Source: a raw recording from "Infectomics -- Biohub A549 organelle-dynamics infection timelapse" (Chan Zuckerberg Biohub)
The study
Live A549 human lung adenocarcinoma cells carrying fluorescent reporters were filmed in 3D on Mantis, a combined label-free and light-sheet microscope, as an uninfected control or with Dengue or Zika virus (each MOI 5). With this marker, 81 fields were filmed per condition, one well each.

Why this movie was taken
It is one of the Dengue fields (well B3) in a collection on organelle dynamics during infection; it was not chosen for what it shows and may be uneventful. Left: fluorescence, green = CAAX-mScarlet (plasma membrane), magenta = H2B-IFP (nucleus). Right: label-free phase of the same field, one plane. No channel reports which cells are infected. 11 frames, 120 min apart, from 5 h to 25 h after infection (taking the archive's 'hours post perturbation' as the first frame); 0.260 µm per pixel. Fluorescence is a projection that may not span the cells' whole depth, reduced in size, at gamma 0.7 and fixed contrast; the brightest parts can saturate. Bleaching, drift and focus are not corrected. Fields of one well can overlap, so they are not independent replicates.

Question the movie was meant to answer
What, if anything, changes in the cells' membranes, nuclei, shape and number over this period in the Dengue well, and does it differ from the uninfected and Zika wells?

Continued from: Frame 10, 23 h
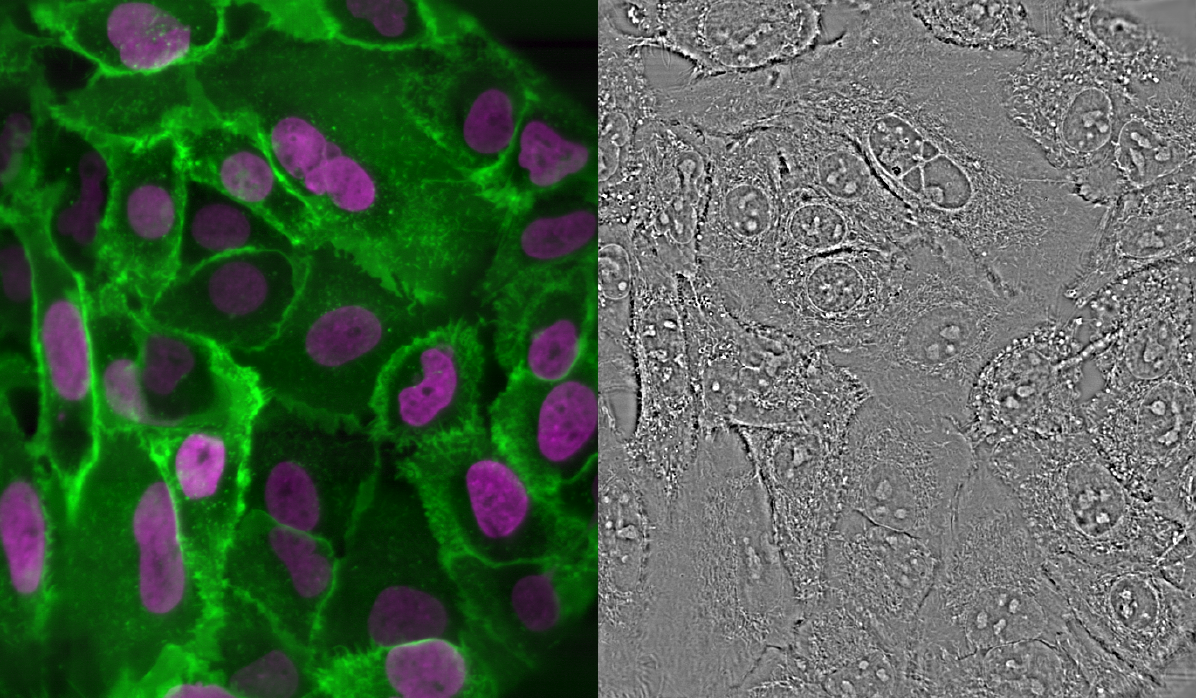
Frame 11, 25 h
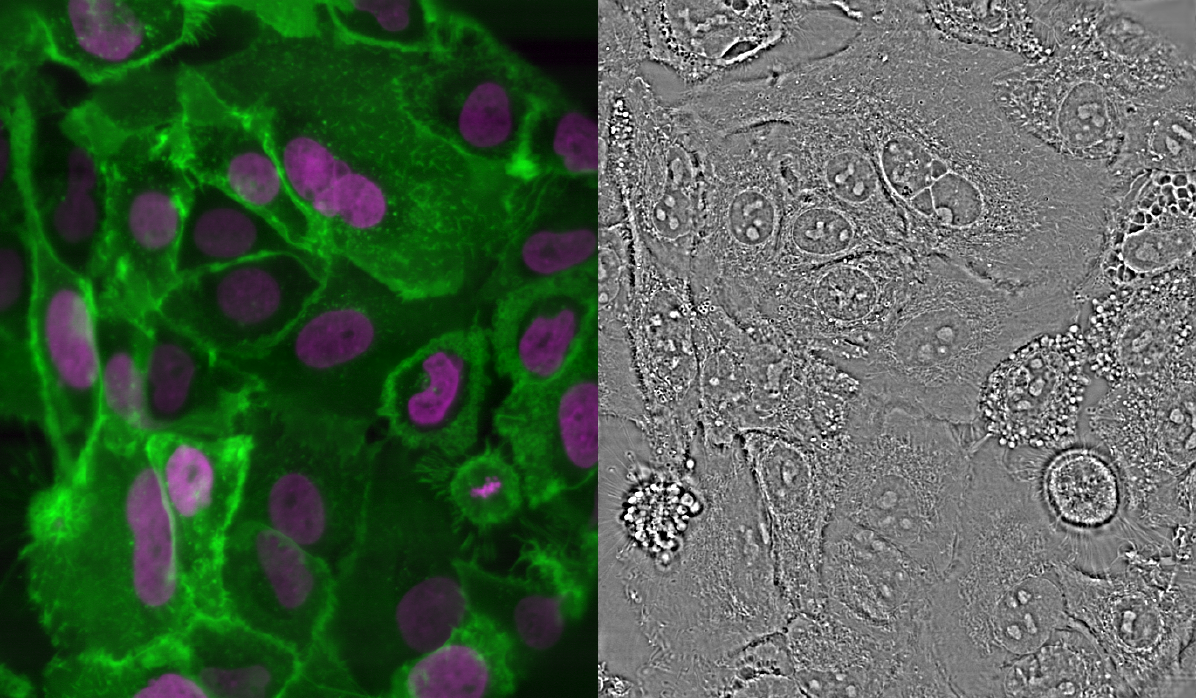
The layer now combines continued division with its first probable death. At the right, a cell that was in interphase at 23 h has rounded up in mitosis: its H2B is condensed into a compact, plate-like mass inside a spherical body, still anchored by radiating retraction fibres. At the left edge, an interphase cell has gone, leaving fibre-streaked substrate beside a dense cluster of blebs with a CAAX rosette and only a faint speck of H2B. That fits retraction and apoptotic blebbing, with most chromatin perhaps above the projection. Dividing cells here can also bleb and leave the projection, but blebs fill this whole mass, which favours death.

Large foam-like vacuoles have abruptly filled one cell near the right edge around an intact nucleus, and smaller dark vacuoles now surround the nucleus of the cell at the upper left edge. They could be swollen ER or endosomes; Zika, a related flavivirus, can cause ER-derived vacuolation [PMC6971992], but so can other stress. The kidney-nucleus cell is crowded with refractile granules, and its bridge is no longer visible, probably through abscission.

CAAX-rich cytoplasm around the dim nucleus has opened on one side, making overlap likelier than the engulfment suggested at 23 h. Without an infection marker, none of this can be assigned to dengue.

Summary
A549 cells form a loose, motile epithelial layer. CAAX-mScarlet shows lamellae, retraction fibres and contacts, and H2B shows chromatin state. At 5 h the layer was incomplete and its chromatin looked interphase. Cells then crawled into gaps, withdrew ruffled sheets and made straighter contacts (13–15 h), as expected of crowding epithelial cells. Nuclei lobed under contact became smooth again (15–17 h), so that deformation was probably mechanical.

Division continued throughout. Daughters appeared at 7 h, 11–13 h and 19–21 h, and most re-spread with intact nuclei. Two sister pairs beside the giant cell at 19–21 h had no parent in the H2B projection; they probably settled from above, where phase had shown a body over the giant cell since early in the movie. A neighbouring cell was in mitosis at 19 h and had probably left two lobed daughters by 21 h. A probable intercellular bridge stretched at 23 h and was no longer visible at 25 h. The giant cell, probably binucleate, persisted and did not divide.

Refractile granules became conspicuous from 21 h. At 25 h one cell was in mitosis, two contained vacuoles, and another had probably died by blebbing. Most cells still looked viable.

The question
Partly. Visible nuclei rose from about 19 at 5 h to about 31 at 25 h (edge fragments included) through division, migration into view and probably cells settling from above, so proliferation did not stop in this field. Membranes changed from ruffled free edges toward cell–cell borders, and most nuclei stayed intact. Crowding, division and some refractile granules also occur in uninfected fields, so none of these is a dengue signature. Rough nuclear counts rose in three uninfected fields but changed little in one other dengue and one Zika field; starting densities differ too much to read this as a viral effect.

The best candidate difference is late vacuolation. Foam-like or large multiple vacuoles appeared in this field at 25 h, in another dengue field at 23–25 h and in the Zika field from 21 h, but were not seen in the three uninfected fields from 15 h to 25 h. With one well per condition, few fields, a single phase plane and no infection marker, this is a lead, not a demonstrated effect. Marker brightness is unreliable because bleaching and focus are uncorrected.

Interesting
1. One right-edge cell filled with foam-like vacuoles around an intact nucleus by 25 h, and a second cell at the upper left held smaller ones. Zika can cause ER-derived vacuoles [PMC6971992], and in A549 cells dengue activates the unfolded protein response by 24 h [PMC2045667], so swollen ER is plausible; endosomes and other stress remain possible. In the other dengue field, one foam-filled cell apparently lost its vacuoles within 2 h, so they may be reversible, although focus could contribute. The vacuolation is clear, its cause unknown. ER and endolysosomal reporters with NS3 or dsRNA staining, counted blind across wells, would test it.

2. Refractile granules crowded several cells from 21 h, including one recent daughter at 25 h. They may be lipid droplets, which dengue increased about threefold in BHK cells at 48 h [PMC2760139], but they could be vesicles or surface blebs, some cells carried granules at 5 h, and similar granules appear late in an uninfected field. I am moderately sure of the increase and unsure of its identity. BODIPY and LysoTracker, counted per cell against infection staining, would help.

3. The giant cell kept two abutting nuclei and small H2B bodies for most of the 20 h while neighbours divided. It may be polyploid and arrested after failed cytokinesis; I am fairly confident it is binucleate, less so that it is arrested. DNA content, lamin, p21 and EdU labelling, with cGAS on the micronuclei, would test this and whether such cells sense infection differently.

